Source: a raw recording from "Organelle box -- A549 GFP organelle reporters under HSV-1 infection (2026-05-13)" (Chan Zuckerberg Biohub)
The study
Live A549 human lung adenocarcinoma cells, each well carrying one of eight GFP-tagged organelle markers, were left uninfected or infected with mCherry-tagged herpes simplex virus 1 (HSV-1) at MOI 3 and imaged on a spinning-disk confocal every 3 h. The collection is a general imaging resource; nobody chose this field for what it shows.

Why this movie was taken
It is one of 16 infected fields (well C2) with the MAP4 marker; 8 uninfected fields (well D2) are the control. Four panels of one field: top left, GFP-MAP4 (microtubules), a maximum projection that may not span the cells' whole depth; top right, label-free phase, one plane; bottom left, the virus's mCherry, which fills infected cells, one plane; bottom right, Hoechst (DNA), one plane. 8 frames, at 0, 3, 6, 9, 12, 15, 18 and 21 h after virus was added; 0.352 µm per pixel. Fluorescence has gamma 0.7 and fixed contrast; the brightest parts can saturate. No correction for bleaching, drift or focus. Cells can move, divide or detach unseen between frames. Fields of one well may overlap and are not independent replicates.

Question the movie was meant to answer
Do the microtubule marker, cell shape, nuclear DNA stain and viral mCherry signal change over 21 h after virus is added, and if so when and in which cells?

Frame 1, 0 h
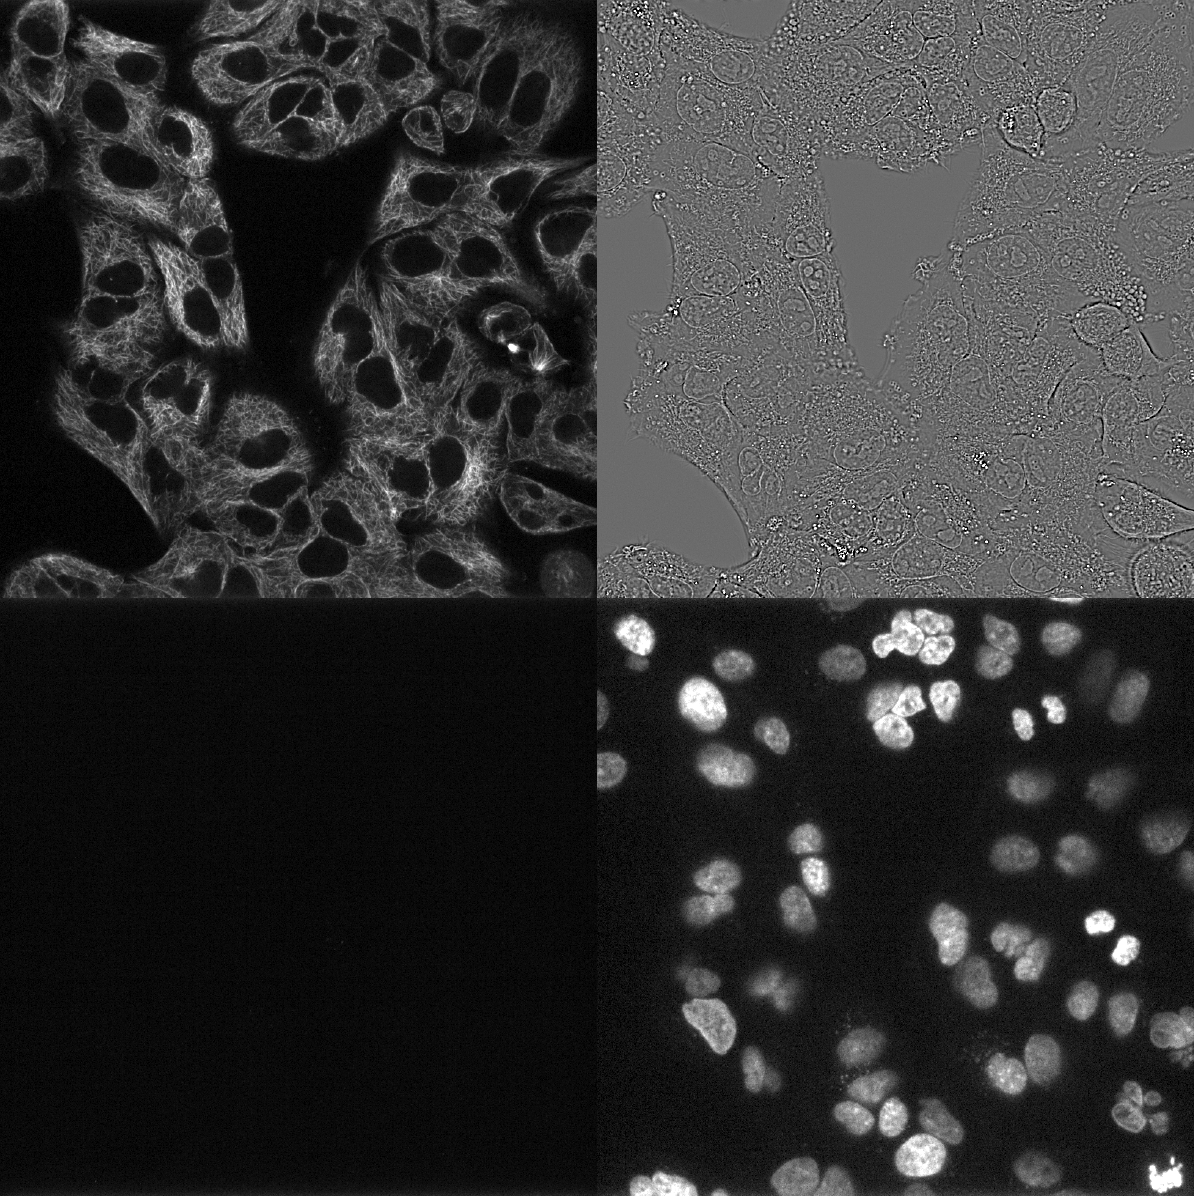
These A549 lung epithelial cells spread as flat islands held together by cell contacts. MAP4 binds along microtubules and stabilises them, so GFP-MAP4 outlines the tracks on which motors move organelles and, when a cell divides, the spindle. From other work, incoming HSV-1 capsids ride dynein along these tracks to the nucleus, where viral DNA is transcribed and copied in compartments that push host chromatin aside; infected cells later often round up and reorganise their microtubules. The experiment asks when viral mCherry appears in each cell, and whether microtubules, shape and DNA change with it.

At 0 h the cells look uninfected in state: mCherry is at background, as expected before viral genes have had time to be expressed, though this cannot show whether virus has already bound or entered. Interphase cells carry dense, fine microtubule networks that run to the cell edges and around nuclei that exclude MAP4. The culture is cycling: one rounded cell has condensed, irregular chromosomes, and a pair with compact DNA and bright MAP4 foci is probably finishing division. Another small, rounded pair may be recent daughters. Several cells already have clustered or lobed nuclei, so such shapes later cannot automatically be blamed on the virus.

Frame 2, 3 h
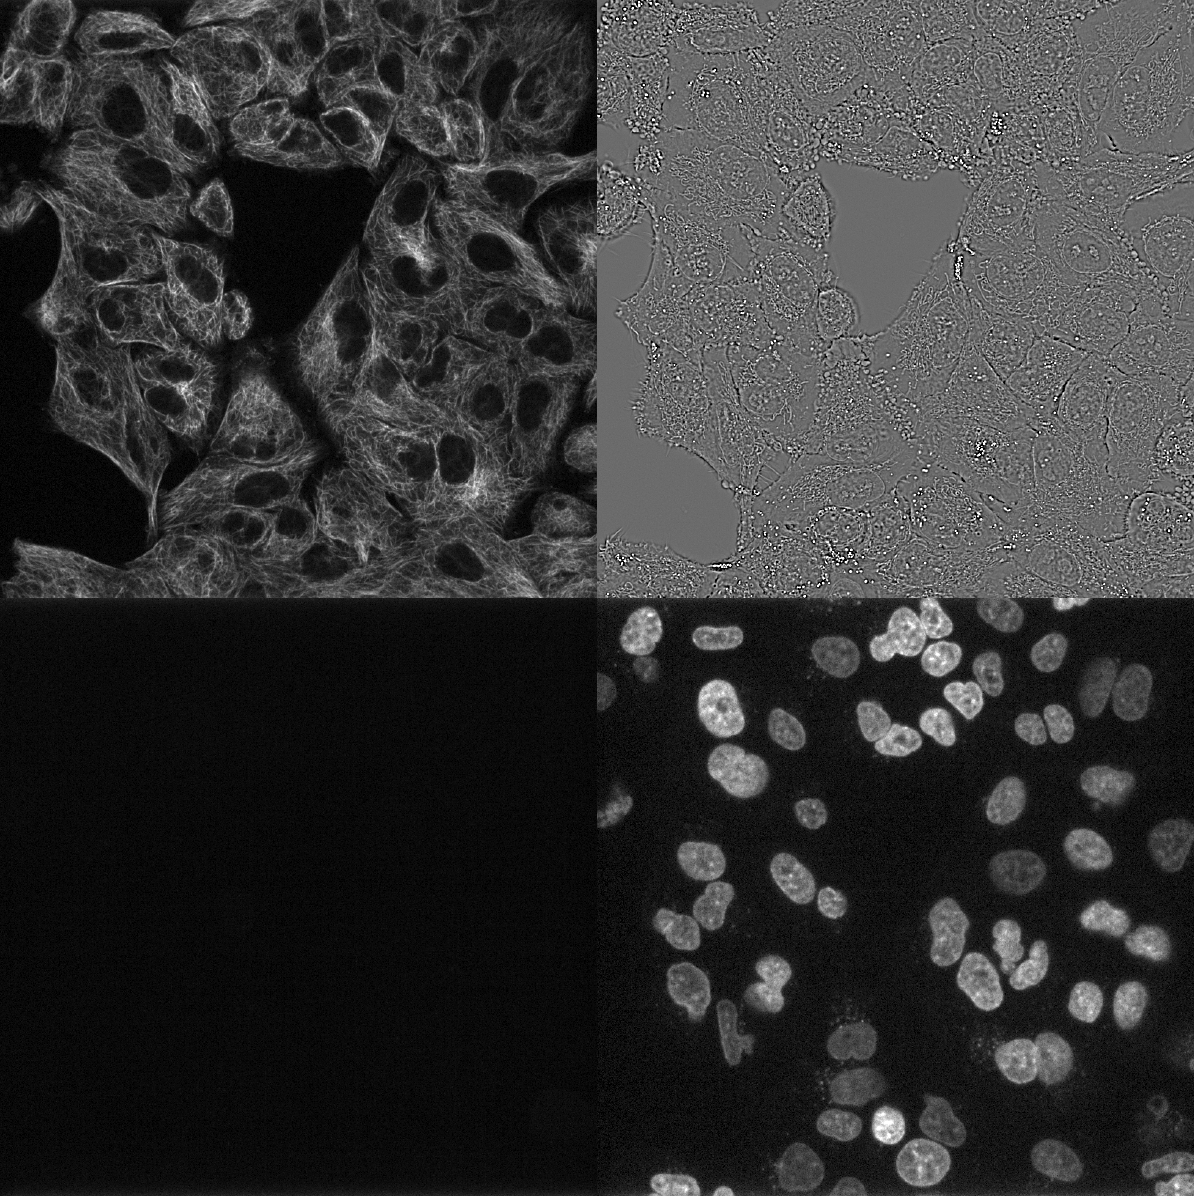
The culture is still crawling and completing divisions, with no detectable viral gene expression: mCherry remains at background in every cell. That does not rule out infection, because capsids could already be at the nucleus while reporter protein is still too scarce to see.

The compact-DNA pair with bright MAP4 foci has left mitosis. Its foci are gone and its nuclei are larger and decondensed within interphase microtubule arrays, supporting the earlier reading of late division. The small, rounded pair has also grown and flattened, as recent daughters would. The condensed chromosomes seen at 0 h are gone, with two nuclei now nearby, probably its daughters, although the division itself was missed.

Cells bordering the central gap have spread into its lower end, still carrying long microtubules to their edges. Two small cells now stand out on the gap's flank. Three interphase nuclei lined that edge at 0 h and three line it now, so these are more likely resident cells that have drawn in than new daughters. Chromatin looks more textured across most nuclei, but sharper focus could explain this without viral remodelling.

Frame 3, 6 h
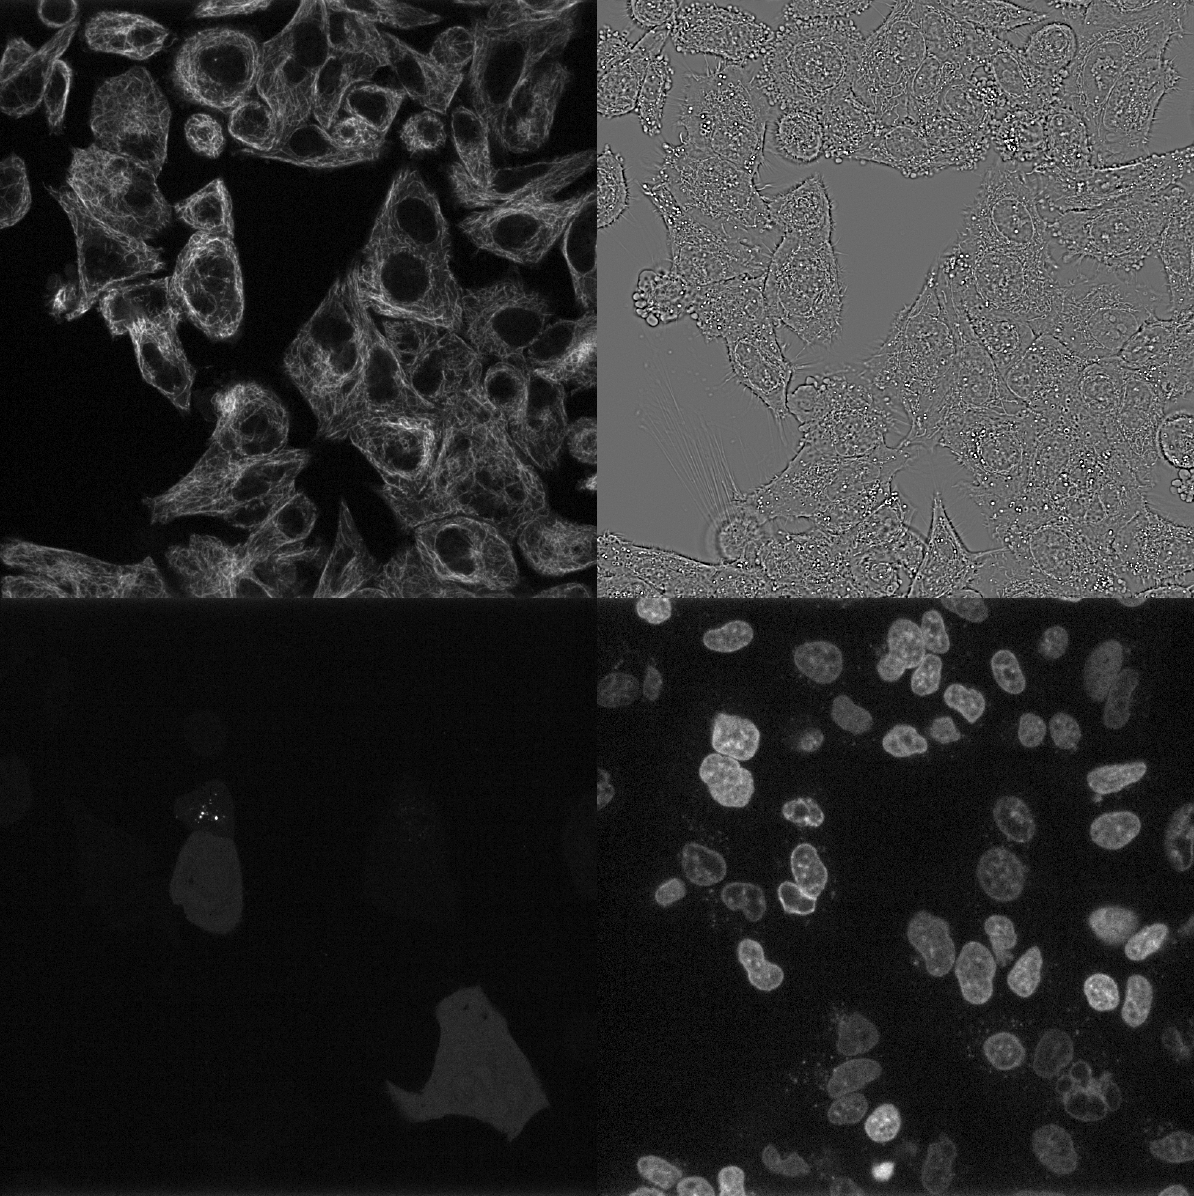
Viral gene expression has become detectable between 3 and 6 h, but not in step: among dozens of cells, mCherry is clear in a large flat cell, an oval binucleate cell beside the gap and the small cell touching it, and barely above background in a few others. Such staggered starts are usual even at high dose (PMC5671993), and unequal viral dose or host-cell state could set them.

DNA is already being rearranged. One nucleus of the oval cell is reduced to a bright chromatin rim, and the small cell's nucleus has dark holes, as expected if viral replication compartments are displacing chromatin. That cell's mCherry puncta lie inside those holes, so its reporter is gathering within the nucleus, probably with viral products, rather than in cytoplasmic vesicles. Some faintly positive cells show rims too. The large cell's ring-like nuclear lobes predate infection.

Microtubules persist: MAP4 hugs the oval cell's edge but forms a mesh in the large cell, which remains spread. Across the field, however, cells have drawn in and islands have opened, with MAP4-covered area falling from about 85% to 70%. The left island has left fibres behind, and a cell without clear mCherry is blebbing, so retraction does not track reporter level.

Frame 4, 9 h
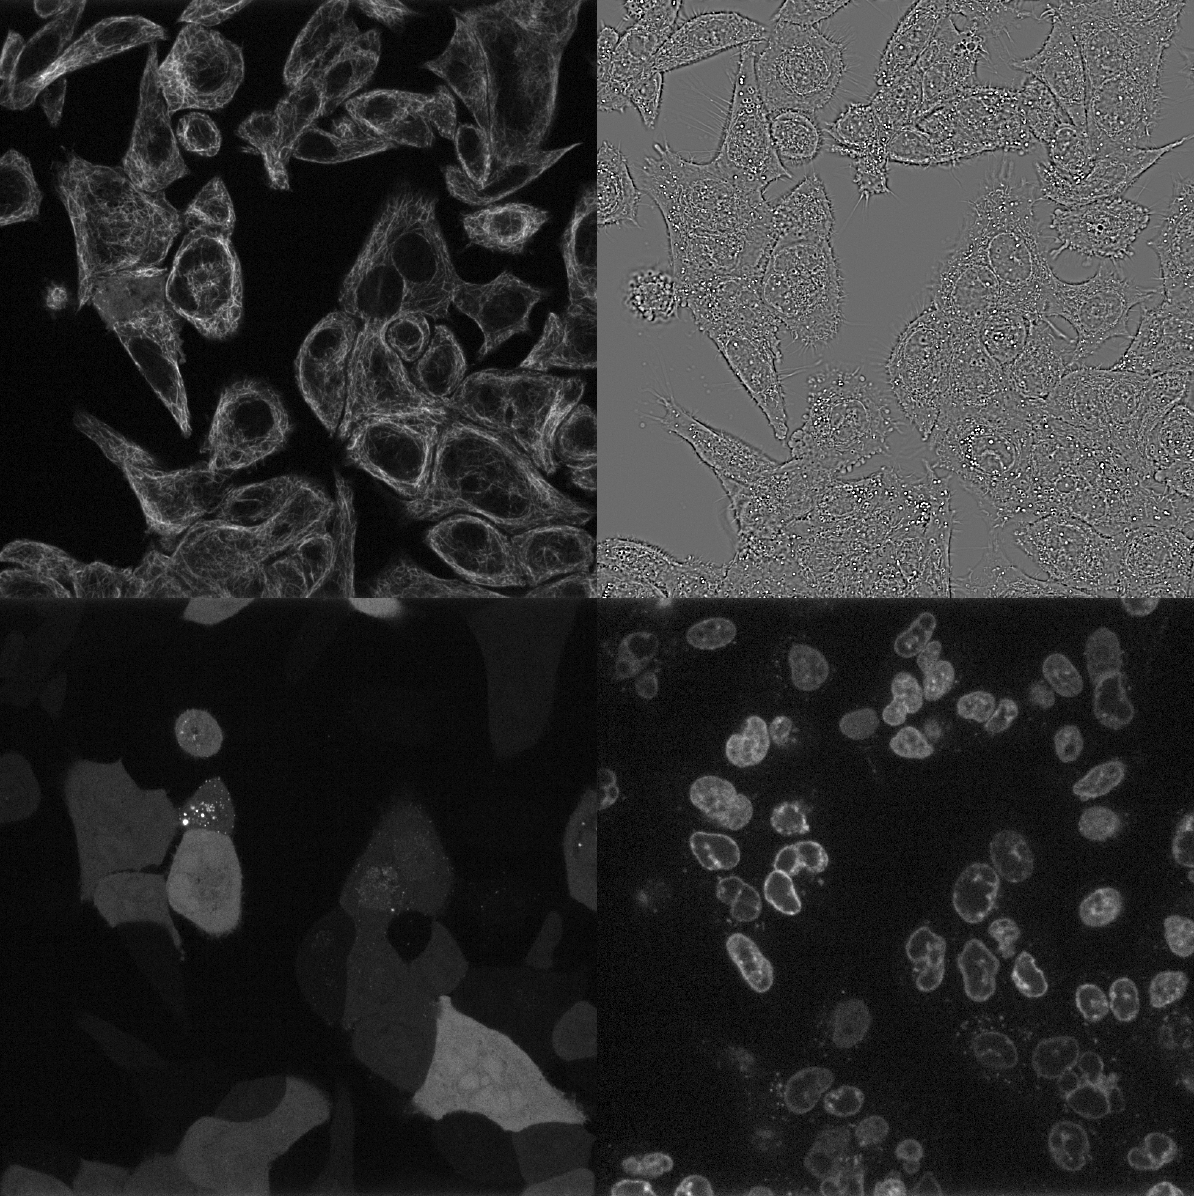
Viral gene expression has spread from a few cells to many. mCherry is brighter in the oval and large flat cells and now clear in the left island and the cells below the gap, but weaker in the central group. A small central cell stays dark among positive neighbours, so staggered starts persist.

Two left-island cells may have fused. At 6 h a seam of microtubules divided a faintly positive lower cell from a negative upper one; now one evenly mCherry-positive sheet with a continuous MAP4 mesh holds both nuclei. The lower nucleus is a chromatin rim and the upper is still filled, as expected if reporter was shared through the cytoplasm before the second nucleus was remodelled.

Chromatin displacement is also advanced in the central cells: several nuclei that were evenly textured at 6 h now have bright rims around dim interiors despite weak mCherry, probably around expanding replication compartments. One speckled mCherry patch overlies such a nucleus.

Microtubules mostly persist, including in the brightest cell. In one left-island positive cell MAP4 looks hazy, perhaps from early filament loss. The upper island has pulled apart while most of its cells remain dim, so retraction can precede clear reporter. The blebbing cell has rounded up and lost its attachments, still without clear mCherry.

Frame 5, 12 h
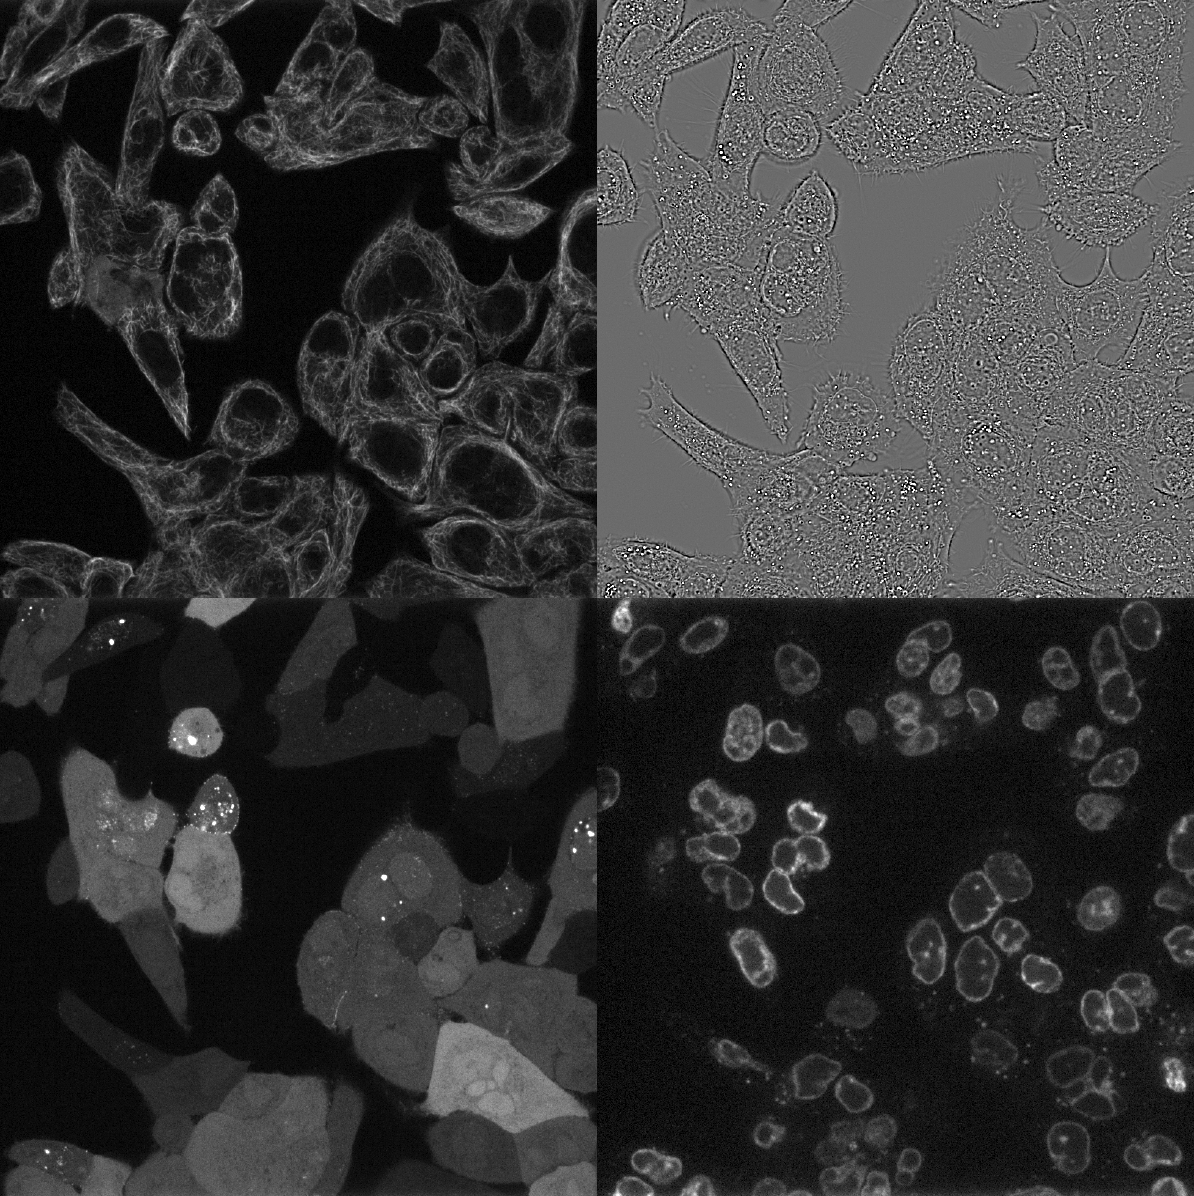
Viral gene expression has now reached nearly every cell, though the starts and levels remain uneven. mCherry has risen sharply in the central group and the large upper-right cell. The small central cell that was dark is now weakly positive, and the upper island is only dimly so, suggesting later starts, lower viral doses or perhaps secondary infection. Several separate upper-island cells have become one evenly dim, multinucleate sheet, perhaps by fusion, though overlap in one plane is possible.

Chromatin displacement has become the common state: about two thirds of the nuclei that can be measured are now rims with a few bright specks around dim interiors, including some in dim cells, consistent with growing replication compartments.

Microtubules are reorganising rather than vanishing. In the oval cell the fine mesh has coarsened into peripheral patches, and in the large flat cell filaments curve around a widened, MAP4-poor nuclear region. Left-island cells have retracted at their edges, with hazy MAP4 persisting. Bright mCherry puncta now lie over the chromatin-poor interiors of some of their nuclei as well as beside them, so viral assemblies inside the nucleus are at least as likely as endolysosomes.

The cell that blebbed and rounded has re-attached: a weakly positive cell with MAP4 filaments now lies against the left island in its place, so blebbing there was probably reversible.

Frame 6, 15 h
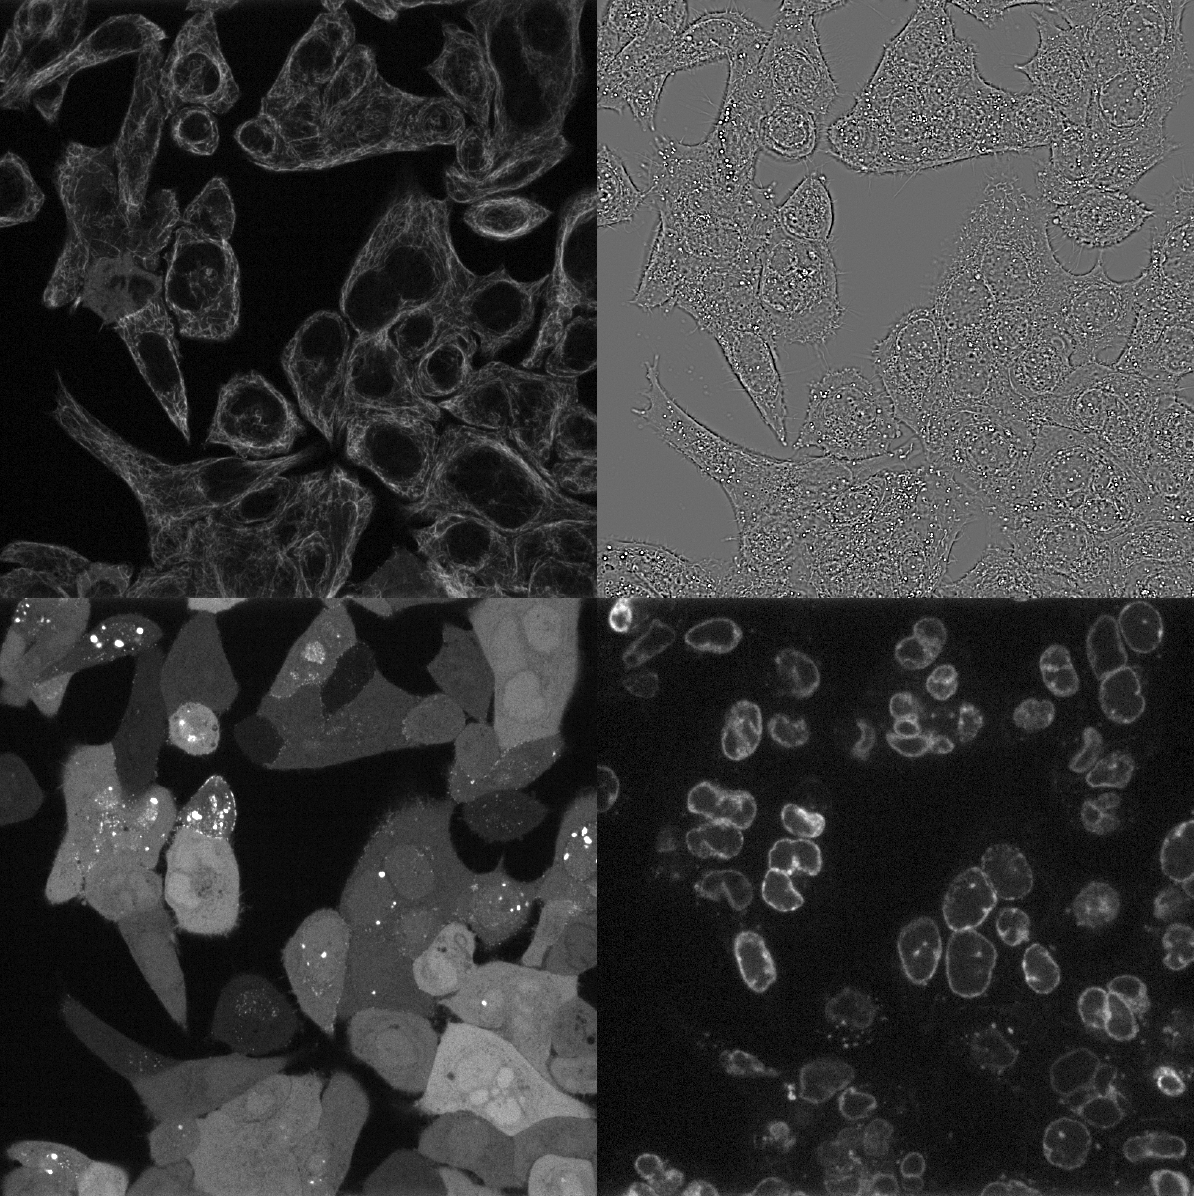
The infection is catching up in late cells rather than causing a general collapse. The isolated cell between the islands, dark at 12 h, now has weak mCherry and fine puncta over its nuclear region, and the upper cells have brightened. Their delay fits lower initial dose, slower host-cell state or secondary infection; timing alone cannot separate these.

mCherry puncta are multiplying. In one upper-island cell a dense new cluster fills the chromatin-poor part of the nucleus, with smaller spots beside it, and spots line several cell edges, most strikingly in the small cell beside the oval cell. Assembly in the nucleus followed by movement of virus particles to the surface would explain this order, although reporter in endolysosomes could add to the cytoplasmic spots. The small central cell has doubled its mCherry and slightly passed its large neighbour. Its own microtubule ring still encloses it, so rising expression explains this better than fusion.

Chromatin rims persist, consistent with continued replication compartments. In the oval cell, MAP4 now forms a central tangle beside its nuclei as well as a peripheral band. Most cells remain spread with filaments, and the late cell has become flatter and more angular, so advanced infection has not yet meant widespread rounding.

